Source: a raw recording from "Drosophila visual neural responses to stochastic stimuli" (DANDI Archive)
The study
The authors alter ion channel expression in single cell types of the fruit fly motion-detection circuit and ask how the timing of excitatory and inhibitory inputs relates to the speed tuning of direction-selective T4 (light edges) and T5 (dark edges) cells. T4 receives excitation from Mi1 and Tm3 and inhibition from Mi4 and the amacrine cell CT1.

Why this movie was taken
It is one of many recordings comparing manipulated flies with genetic controls. This living female has RNAi against the calcium channel cacophony in CT1. T4 and T5 express GCaMP6f (brighter when calcium rises), imaged by two-photon (930 nm) in the optic lobe. Left: fluorescence, fixed contrast. Right: dF/F against each pixel's 25th percentile in this clip, -38% (black) to +316% (white). The session used visual stimuli including random gratings; what was shown during this clip, and when, is not stored. 195 frames, 0 to 59.69 s, each averaging 4 raw frames (about 0.31 s, taking 13 Hz as correct), so faster changes are blurred. Only the first 780 of 12762 raw frames are included. 1 px smoothing; apparently already motion-corrected, so jumps or black margins may occur; bleaching uncorrected. Stripes or uniform flicker are probably stray stimulus light. Scale not recorded; orientation may be rotated or mirrored.

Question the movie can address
Does T4/T5 calcium fluorescence change during the clip and, if so, where, when and how?

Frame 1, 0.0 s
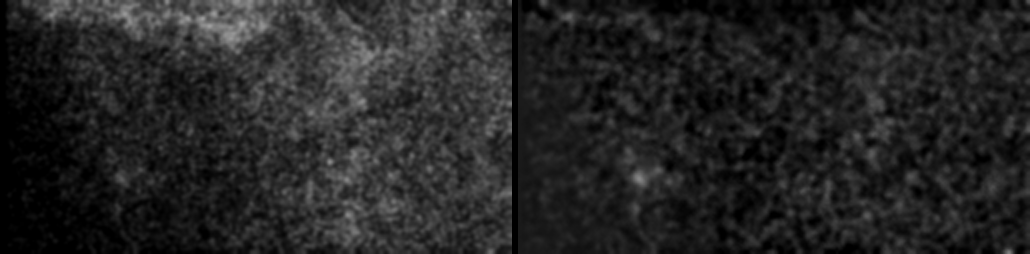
T4 and T5 are the first direction-selective neurons in the fly's motion pathway, T4 for light edges and T5 for dark ones. Each compares inputs from neighbouring points in visual space. In T4, Mi1 and Tm3 supply excitation, while Mi4 and CT1 supply inhibition that helps veto motion in the non-preferred direction, so the relative timing of these inputs should shape speed tuning. CT1 is a single large cell per optic lobe, known from other work to contact nearly every column with locally independent terminals. Knocking down cacophony, its presynaptic calcium channel, should weaken or retime its inhibition, probably by reducing transmitter release. GCaMP6f reports the result as calcium in T4/T5 processes.

At the start, these processes are mostly near their own low calcium level: dF/F is dim and grainy across the neuropil, including the close-up. The strongest resting fluorescence forms a band along one edge, with a more diffuse region beside it, probably reflecting dense labelled neurites rather than stronger activity, because neither stands out in dF/F. One small patch in the sparsely labelled zone is modestly raised, perhaps a few active terminals. Single T4/T5 cells and lobula plate layers cannot be identified here, and one frame cannot separate weak activity from photon noise.

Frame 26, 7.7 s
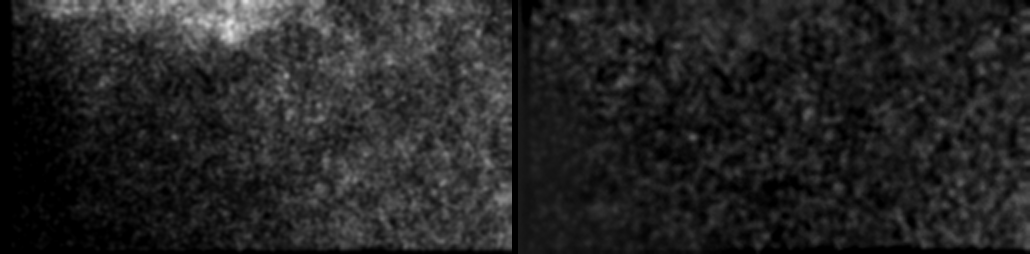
T4 and T5 settle into quiet after a brief, weak activation at the start. Over the first second fluorescence in the diffusely labelled neuropil rises by about a fifth above its level at 0.0 s, highest at 0.3 to 0.6 s, and is gone by about 1.8 s. Stray light does not change with it, so it is probably a broad, shallow calcium rise, perhaps a response to the screen or laser switching on; a small tissue shift may add to it. Clips from control flies also begin raised and settle within about two seconds, which fits a shared trigger.

After that no group of processes holds a calcium rise for long; the only hint is a faint streak midway across the neuropil at 4.0 to 4.6 s. T4/T5 need suitably oriented motion to drive them strongly, so probably no effective stimulus is reaching them. Weaker CT1 inhibition has not produced visible spontaneous bursts. It could still have raised resting calcium, because dF/F is measured against each pixel's own low level and would hide a steady increase.

The raised patch in the sparsely labelled zone is gone by 1.2 s and does not return. It may have been a brief calcium transient ending. The dense neurite band looks a little brighter and deeper without a matching dF/F rise, which fits small tissue displacement better than activity.

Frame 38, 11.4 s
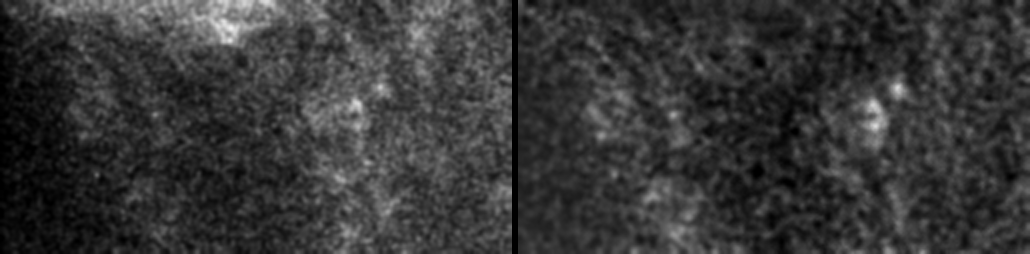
Groups of T4/T5 processes become active as stimulus light starts to rise, ending the quiet period. A faint calcium haze appears in the sparsely labelled zone from 8.6 s. In the diffusely labelled neuropil, one cluster then starts rising at about 9.5 s and is clear by 10.2 s; by 11.4 s its strongest signal has moved to its side away from the sparsely labelled zone, with a separate spot just beyond. Far out in the sparse zone, paired puncta light up at 10.8 s, become a ring-like group at 11.1 s and fade by 11.4 s as a patch nearer the lower margin rises.

The tissue-free margin brightens from about 9.5 s and doubles by 11.4 s, so more light is reaching the fly, which a light edge or bar entering its view would do. Clips from control flies also leave their quiet at about 8 to 9 s. Spontaneous activity is therefore unlikely, and Mi1 and Tm3 are probably now exciting T4 in successive columns of the retinotopic map. The same stray light lifts dF/F everywhere, so the paler background is not calcium. Since controls respond on the same schedule, the onset does not depend on the CT1 knockdown.

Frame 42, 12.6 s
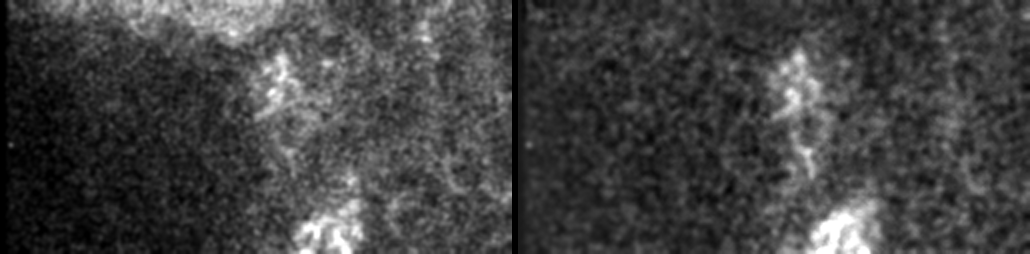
A calcium response now sweeps across the T4/T5 map from the sparsely labelled zone toward the diffusely labelled neuropil, on two roughly parallel fronts. Between 11.7 and 12.6 s each advances about a quarter of the field's width. The one at the field's lower margin strengthens steadily, with parts reaching the top of the dF/F scale. The other stays weak and blurs at 12.3 s, then flares at 12.6 s into a branched arbor with a fine process trailing from it. Processes already passed fall dark within a few hundred milliseconds, and the earlier cluster fades by 12.3 s.

Stray stimulus light is climbing throughout, so the sweep is probably a light edge crossing the eye and exciting T4 columns in turn, each briefly, with GCaMP6f decay setting part of the tail. Clips from control flies, including two with the unmanipulated CT1 driver, show a sweep within the same second or two, so it is time-locked to the stimulus and does not need the CT1 knockdown. Tissue displacement is below 2% of the field's width, too small to carry signal this far. The uneven strength may reflect local contrast, direction preference or how much arbor lies in focus.

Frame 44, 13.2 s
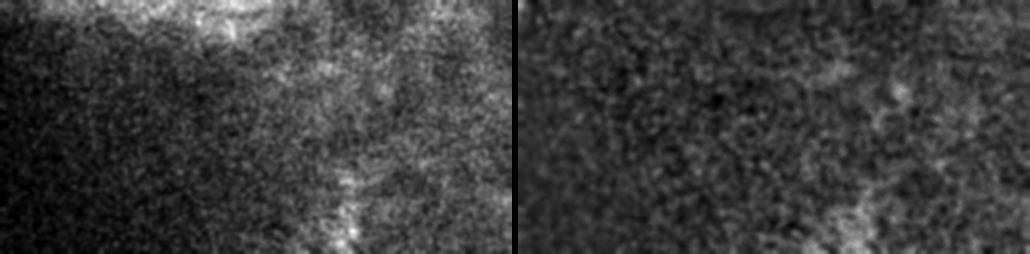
The T4/T5 response collapses within 0.6 s, probably because the edge has moved beyond these receptive fields. Stray stimulus light is still rising slightly, so the light edge has more likely travelled on than stopped. The strong cluster at the lower margin advances only a little: at 12.9 s its peak shifts toward its leading side as its trailing side dims, and by 13.2 s only a modest dF/F rise remains. The weaker front keeps moving as it fades. Its branched arbor gives way to a second lobe ahead of it at 12.9 s, then to a small spot further into the diffusely labelled neuropil. The fine process also goes dark.

Fading this quickly fits calcium entry ending and GCaMP6f relaxing, though a small tissue shift at 13.2 s may exaggerate it by changing focus. Responses at the sweep typically halve in about 0.6 s, within a frame or so of the control clips, so the CT1 knockdown has not visibly prolonged them. Falling excitation or the remaining inhibition, including Mi4's, could end them.

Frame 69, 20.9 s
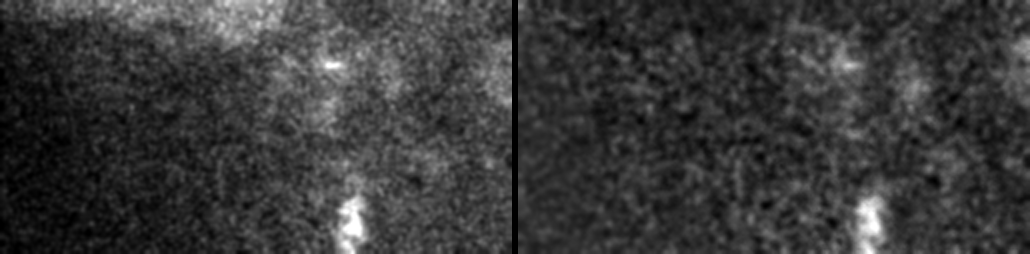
T4/T5 processes are now active repeatedly at fixed sites, in two groups with different timing. The sweep first reaches the far side of the diffusely labelled neuropil, where calcium is up from about 14.2 to 15.1 s, supporting an edge that moved on. From 15.1 s the lower-margin cluster and a punctum near the neurite band rise and fall together about once a second and stay above the grain for most of the time to 20.9 s. From 18.5 s two clusters deeper in the diffuse neuropil join, rising together but independently of the first pair. The deep pair is strong at 19.4 to 19.7 s when the lower cluster is low, yet all four sites are bright at 18.8 and 20.0 to 20.3 s, so they are not alternating.

Stray light has levelled off, so no edge appears to be crossing and none of these sites travels. A bright screen, or a pattern of steady mean brightness, could be holding certain cells active. The ups and downs partly follow image sharpness, so small focus changes probably shape them. Control clips also show local activity at fixed sites in this period, so seconds-long firing here is not a sign of the CT1 knockdown.

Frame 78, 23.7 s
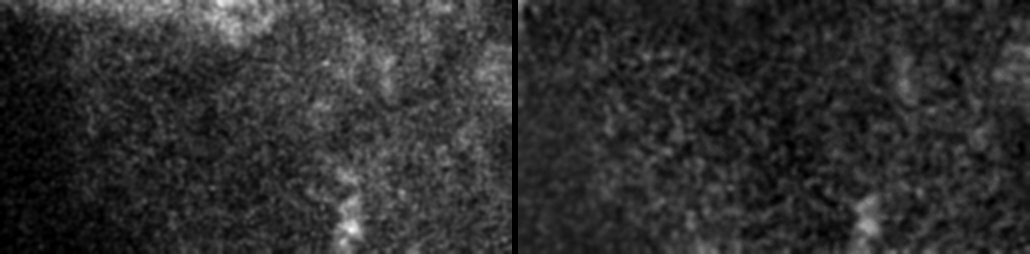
T4/T5 activity weakens at the fixed sites as stimulus light begins to fall, and a new response enters the map. The lower-margin cluster loses most of its calcium signal by 21.5 s, falls to the grain by 22.2 s, then recovers to a clear peak at 23.1 s. Deeper in the diffuse neuropil, a compact spot and the haze around it are gone by 21.5 s, while a neighbour further from the sparsely labelled zone brightens, peaks at 22.2 s and fades.

Far out in the sparsely labelled zone a patch appears at 22.8 s, becomes a band at 23.1 to 23.4 s, and by 23.7 s has given way to a weak haze and spots further inward, near the lower margin. The tissue-free margin has been dimming since about 21 s, so this is probably a dark edge entering in the same direction as the earlier light edge, now driving T5 rather than T4. Part of the general dimming in dF/F is the loss of stray light, not calcium. The smaller responses could also reflect adaptation or a slight focus change; they cannot be assigned to the CT1 knockdown.

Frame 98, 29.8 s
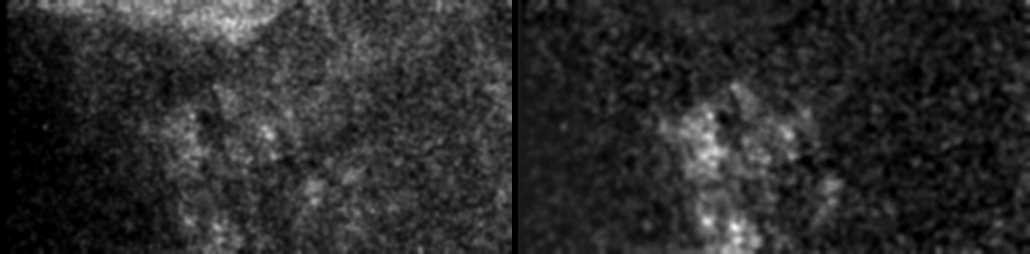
The T4/T5 wave that entered the sparsely labelled zone now crosses the map, then slower local activity takes over. By 24.0 s it is a strong cluster partway along the lower margin and by 24.6 s an arc of active processes along the border, an inward sweep of about a quarter of the field's width in under a second. Stray light falls throughout and reaches its floor by about 26 s, so a dark edge is probably driving T5 columns in turn. Control clips show a sweep at the same moment.

A bright ring appears just beyond the arc at 25.5 s, dims and breaks into spots by 27.7 s, and edges back toward the sparse zone. It is probably labelled terminals around an unlabelled process, though a soma is possible.

From 28.3 s puncta at the sparse-zone border light up, and by 29.8 s a broad mosaic fills the border and reaches the lower margin and the diffuse neuropil. Stray light hardly changes, so no moving edge is evident, and the activity spreads several times more slowly than the sweeps. A weak or low-contrast stimulus, or activity on a dark screen, could explain it. The neurite band thickens without a dF/F rise, so tissue shift probably contributes little. Nothing ties the lingering to the CT1 knockdown.

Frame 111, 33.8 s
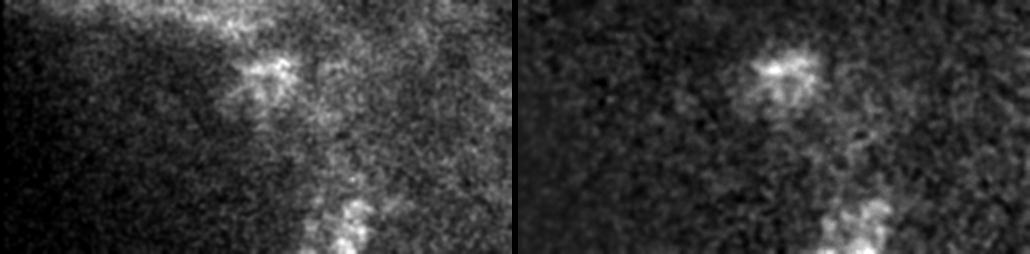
The slow T4/T5 activity moves inward in steps, then different groups fire as stimulus light begins to return. The broad mosaic weakens by 30.5 s, and the columns at the sparse-zone border are dark by 31.1 s, when two adjoining lobes midway light up. One fades; at the other, calcium fills a tapering, branched arbor by 32.0 s, probably terminals and the neurite feeding them. It stays active in place until 32.9 s and is a trace at 33.2 s. From 28.3 s the activity has moved only about a fifth of the field's width in three to four seconds, several times slower than the edge-driven sweeps and without a change in stray light, so its cause is uncertain.

A spot at the lower margin appears at 32.9 s and strengthens, and a faint ring shows midway at 33.2 s. By 33.8 s two strong clusters are active, one near the dense neurite band and one at the lower margin. The tissue has shifted by about 4% of the field's height, enough to blur exact positions but not to create such intense signals. Stray light starts creeping up from about 32.5 s, so another light edge is probably entering and recruiting T4. The contribution of the CT1 knockdown cannot be judged here.

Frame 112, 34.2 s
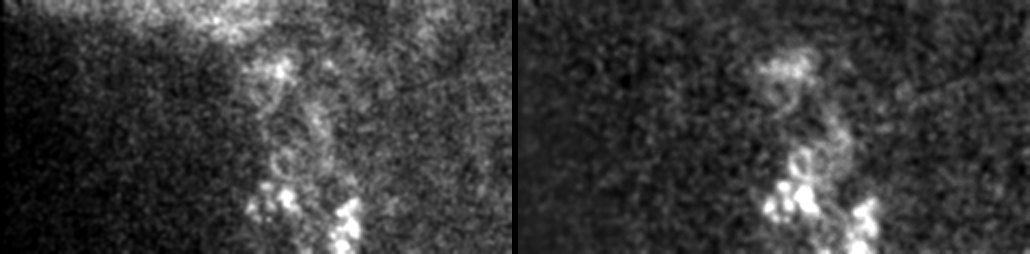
A further group of T4/T5 processes at the sparse-zone border becomes strongly active within one frame (about 0.3 s), while the lower-margin cluster stays bright and the one near the neurite band dims. Several discrete puncta reach the top of the dF/F scale where there was only grain at 33.8 s. They are probably synaptic swellings filling with calcium. A weaker ring beside them, perhaps labelled processes around an unlabelled profile, and fainter arcs reach partway toward the dimming cluster.

Activity now lies in a broken line across the neuropil while stray stimulus light is climbing, which fits one light edge exciting a row of T4 columns together. One step gives no direction.

The neurite band has thickened again, so a depth shift may have sharpened the puncta, but in-plane displacement is only about 2% of the field's height. Such a strong, local rise probably needs real calcium entry. Equally strong clusters appear at this moment in control clips, so the intensity is not evidence of weaker CT1 inhibition.

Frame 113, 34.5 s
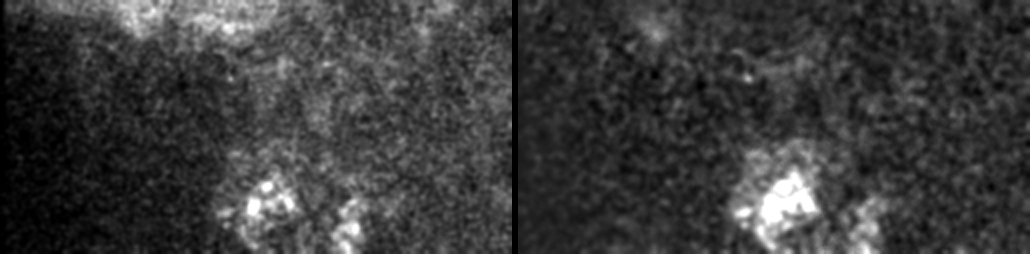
T4/T5 activity now concentrates at the sparse-zone border and has begun to travel outward. The strongest signal has moved about 5% of the field's width toward the sparse zone since 34.2 s, while the other active groups fade. The puncta there become a larger patch at the top of the dF/F scale, the strongest response of the clip so far, but fluorescence still resolves separate puncta, so this is probably a dense set of active swellings, some from neighbouring cells. A weaker halo and a spot extend slightly further out, opposite to the earlier inward sweeps. Meanwhile the lower-margin cluster dims, the ring and arcs disappear, and the cluster near the neurite band shrinks to a faint trace.

Stray light is still rising, so a light edge is probably now exciting these columns. Losing so much structure in one 0.3 s step could also involve a depth change, and the neurite band shows a modest local dF/F rise where its outline has shifted. The tissue barely moves along the direction of travel, however, so displacement does not explain the patch's shift. Its size cannot be assigned to the CT1 knockdown.

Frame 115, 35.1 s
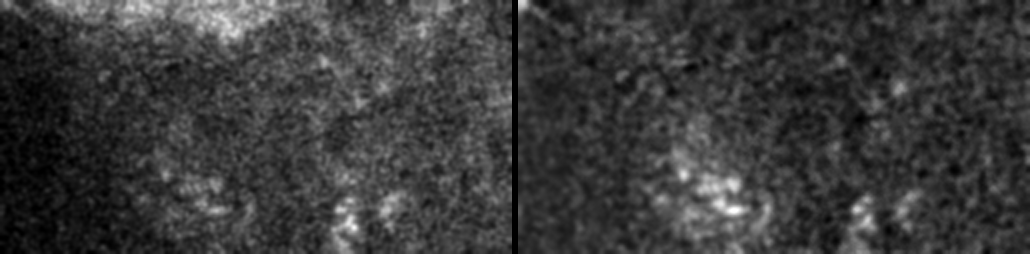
T4/T5 activity at the sparse-zone border spreads outward as it weakens. By 34.8 s the saturated patch has mostly gone dark, and the strongest signal is in processes on its sparse-zone side, including an elongated one where only a small leading spot was active at 34.5 s. That process stays nearly in place and dims by 35.1 s, while weaker puncta appear still further out.

The lower-margin cluster barely moves, so sideways tissue displacement cannot explain this. The columns are being excited in the reverse order from the earlier inward sweeps while stray light climbs steeply, so a light edge is probably now moving the opposite way. It would drive T4 cells of the opposite preferred direction from those in the first sweep. Control clips show the same reversal at this time, so it belongs to the stimulus and not to the knockdown.

The lower-margin cluster stays moderately active and gains a neighbour on its far side. The border columns' rapid fall again shows no seconds-long persistence under CT1 knockdown.

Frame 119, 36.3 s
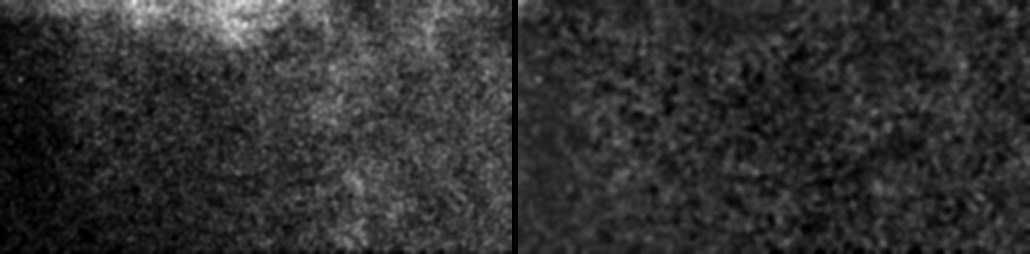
T4/T5 activity continues outward from the border into the sparsely labelled zone as a fading wave, then stops. At 35.4 s the compact puncta have given way to a dimmer oblique band of active processes on their sparse-zone side. By 35.7 s that band is further out and weaker, by 36.0 s only its leading patch persists, barely advancing, and at 36.3 s only grain remains. The lower-margin cluster and its neighbour lose most of their dF/F signal by 35.4 s, although resting fluorescence stays there in the same place, so sideways displacement does not explain the travel.

From 34.2 to 35.7 s the wave has covered about 40% of the field's width, a pace similar to the first inward sweep but reversed. With stray light now high, this completes the reading of a light edge crossing the other way. T4 subtypes of opposite preferred direction have probably taken turns, although subtypes cannot be identified here. The fading may reflect sparser labelling, defocus or the edge leaving these receptive fields. Field-wide dF/F remains raised because of the stray light, not calcium. Again, nothing shows persistent activity under CT1 knockdown.

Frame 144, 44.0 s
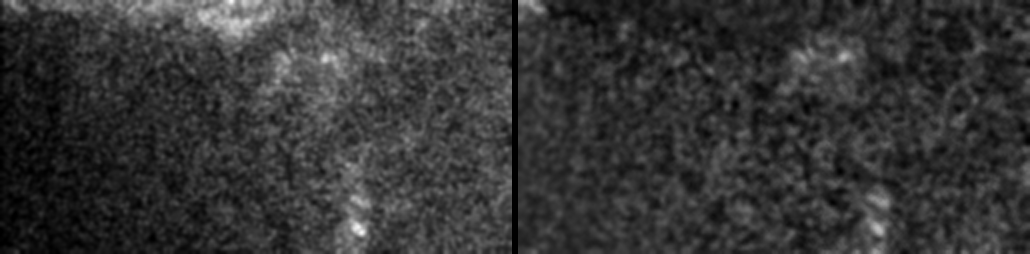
T4/T5 processes become active again after the 36.3 s quiet, but now at three separate sites that stay in place; no sweep occurs. From 36.9 s calcium is up in a compact spot near the neurite band, probably one or a few synaptic swellings, and in the lower-margin cluster. These are the same two sites that fired after the first light edge, and again stimulus light is on a bright plateau. Both weaken by 38.8 s as a patch midway into the sparsely labelled zone appears. All three are raised at 40.0 s. The patch stays active in every frame from 38.5 to about 43 s and is gone by 44.0 s, while the lower cluster recovers and puncta near the band spread slightly toward the sparse zone.

Steady light with no travelling front suggests tonic firing of particular cells on a bright screen, or repeated drive by a pattern that does not change mean brightness; independent spontaneous activity remains possible. The patch's four-second response, far longer than those at the sweeps, fits sustained drive, and control clips also have fixed sites active for a second or more on this plateau, so nothing links it to the CT1 knockdown. The lasting dF/F rise at the neurite band's corner is probably tissue shift.

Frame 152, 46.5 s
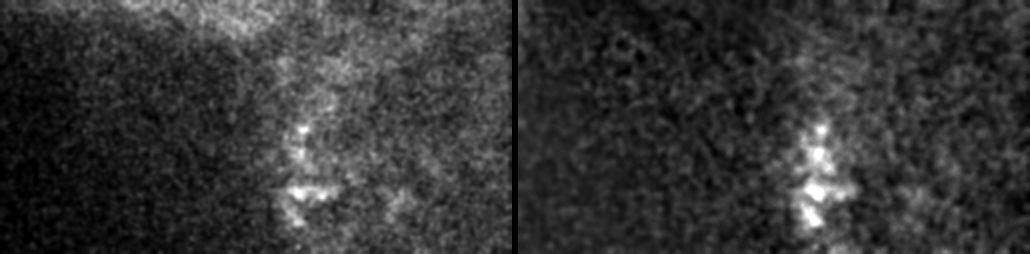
T4/T5 activity passes through a brief response deep in the neuropil, fades, then returns strongly along the sparse-zone border as stimulus light falls. By 44.9 s calcium has risen in a compact cluster in the diffuse neuropil, at one of the deep sites active around 19 to 20 s, while the group near the neurite band shrinks to one punctum. The deep cluster is down to haze by 45.5 s, when the lower-margin cluster has also nearly faded.

At 46.2 s processes at the border become weakly active. By 46.5 s a short, bar-like process has brightened in place, joined by puncta on both sides that reach the top of the dF/F scale. The tissue-free margin has dimmed by nearly a third since 44.6 s, so a dark edge is probably exciting this row of T5 columns almost together, having perhaps passed the deep cluster first. No travel within the row is visible yet.

The raised dF/F at the band's corner disappears by 46.2 s, consistent with tissue shift, and refocusing may sharpen the puncta. The bar's stable position favours real calcium entry. Control clips also respond here, so the rise cannot be assigned to weaker CT1 inhibition.

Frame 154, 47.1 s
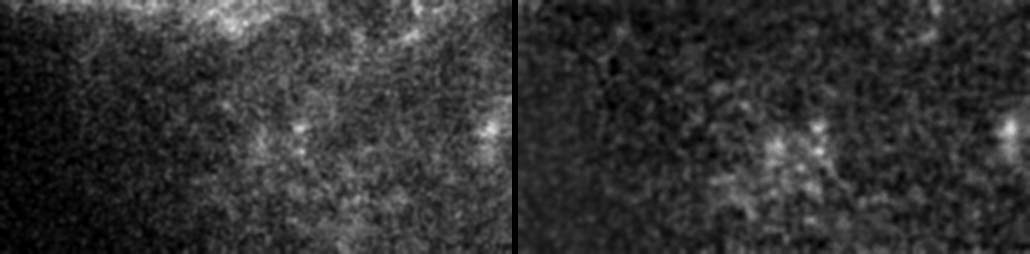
T4/T5 activity spreads outward from the border into the sparsely labelled zone, supplying the travel I could not see at 46.5 s. By 46.8 s the saturated border row has dimmed and its bar-like process has gone dark, while a neighbouring patch on the sparse side has become active. By 47.1 s both are weak, and a faint haze of raised calcium lies further out, about a sixth of the field from the row. One border punctum stays in place as it dims, so sideways tissue shift does not explain this, though a depth change may have hastened the bar's loss.

Pace and direction resemble the earlier outward wave, but stray light is now falling rather than rising, so a dark edge moving that way is probably exciting successive T5 columns. T4 and T5 would then have carried the same outward motion in turn, one for light and one for dark. Meanwhile a compact cluster at the far side of the diffuse neuropil rises faintly, then strongly, well behind the front and without moving. The border's quick fall again shows no seconds-long persistence under CT1 knockdown.

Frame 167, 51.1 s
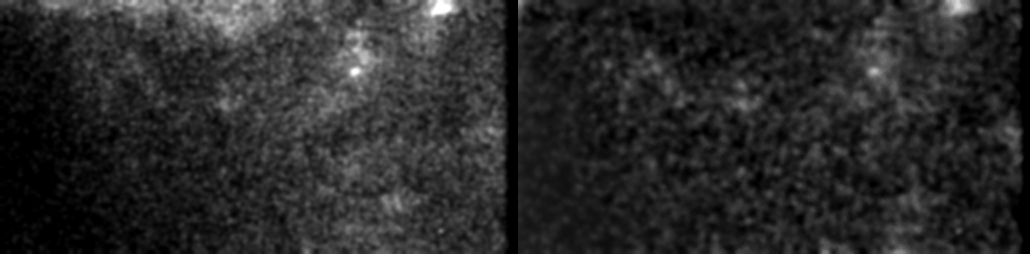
The outward wave does not die in the haze I described at 47.1 s. By 47.7 s T4/T5 processes about a fifth of the field further into the sparsely labelled zone are strongly active, as an elongated band with puncta lying across the direction of travel, also visible in raw fluorescence. It dims to a faint haze by 48.3 s. This fits one dark edge exciting a row of T5 columns nearly together, then leaving them, as stray light continues down to its floor by about 49 s. Control clips show an outward response in the same second or two. Low resting fluorescence there may exaggerate its dF/F.

The far-side cluster stays in place through 50.5 s, dimming at 48.3 s and partly recovering, so it is not part of a travelling front. Puncta beyond the neurite band's end intensify from 49.2 s, and a nearby punctum gains a halo by 51.1 s, perhaps a local arbor responding. These seconds-long signals outlast the edge on a dim screen, so they may be sustained drive or ongoing activity. Tissue shift, evident in the black margin from 50.5 s, may contribute to these changes and the far cluster's loss by 51.1 s, so they cannot be assigned to CT1 knockdown.

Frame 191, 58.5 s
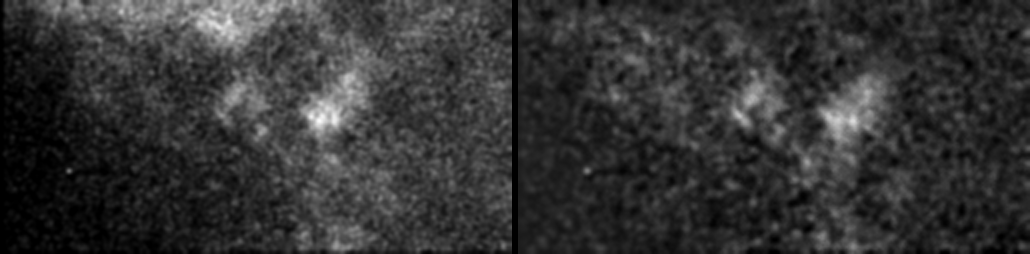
T4/T5 processes fall quiet together, then reactivate as stimulus light returns. By 52.3 s the puncta and halo near the neurite band are gone and the spot beyond its end is fading; from 53.2 to 56.6 s there is only grain. Resting fluorescence persists in the diffuse neuropil, so gross loss of focus is unlikely. Stray light sits at its floor, so the screen was probably dim and still, as in the opening seconds.

At 57.2 s scattered puncta, probably synaptic swellings, light up around the sparse-zone border and at the lower margin. From 57.5 to 58.2 s the border puncta form a clear, stationary ring, probably active processes around an unlabelled core, though a soma with a dark nucleus is possible. By 58.5 s the ring has faded to a mottled remnant, and a broad, strong cluster has appeared deeper in the diffuse neuropil, at the site that fired first about 48 s earlier.

Stray light rises from about 56.6 s with the same course as then, so the stimulus sequence has probably restarted, and these responses are evoked. The tissue has shifted a little and the neurite band looks thicker, yet its dF/F changes little. The silence shows no ongoing activity under CT1 knockdown without effective drive.

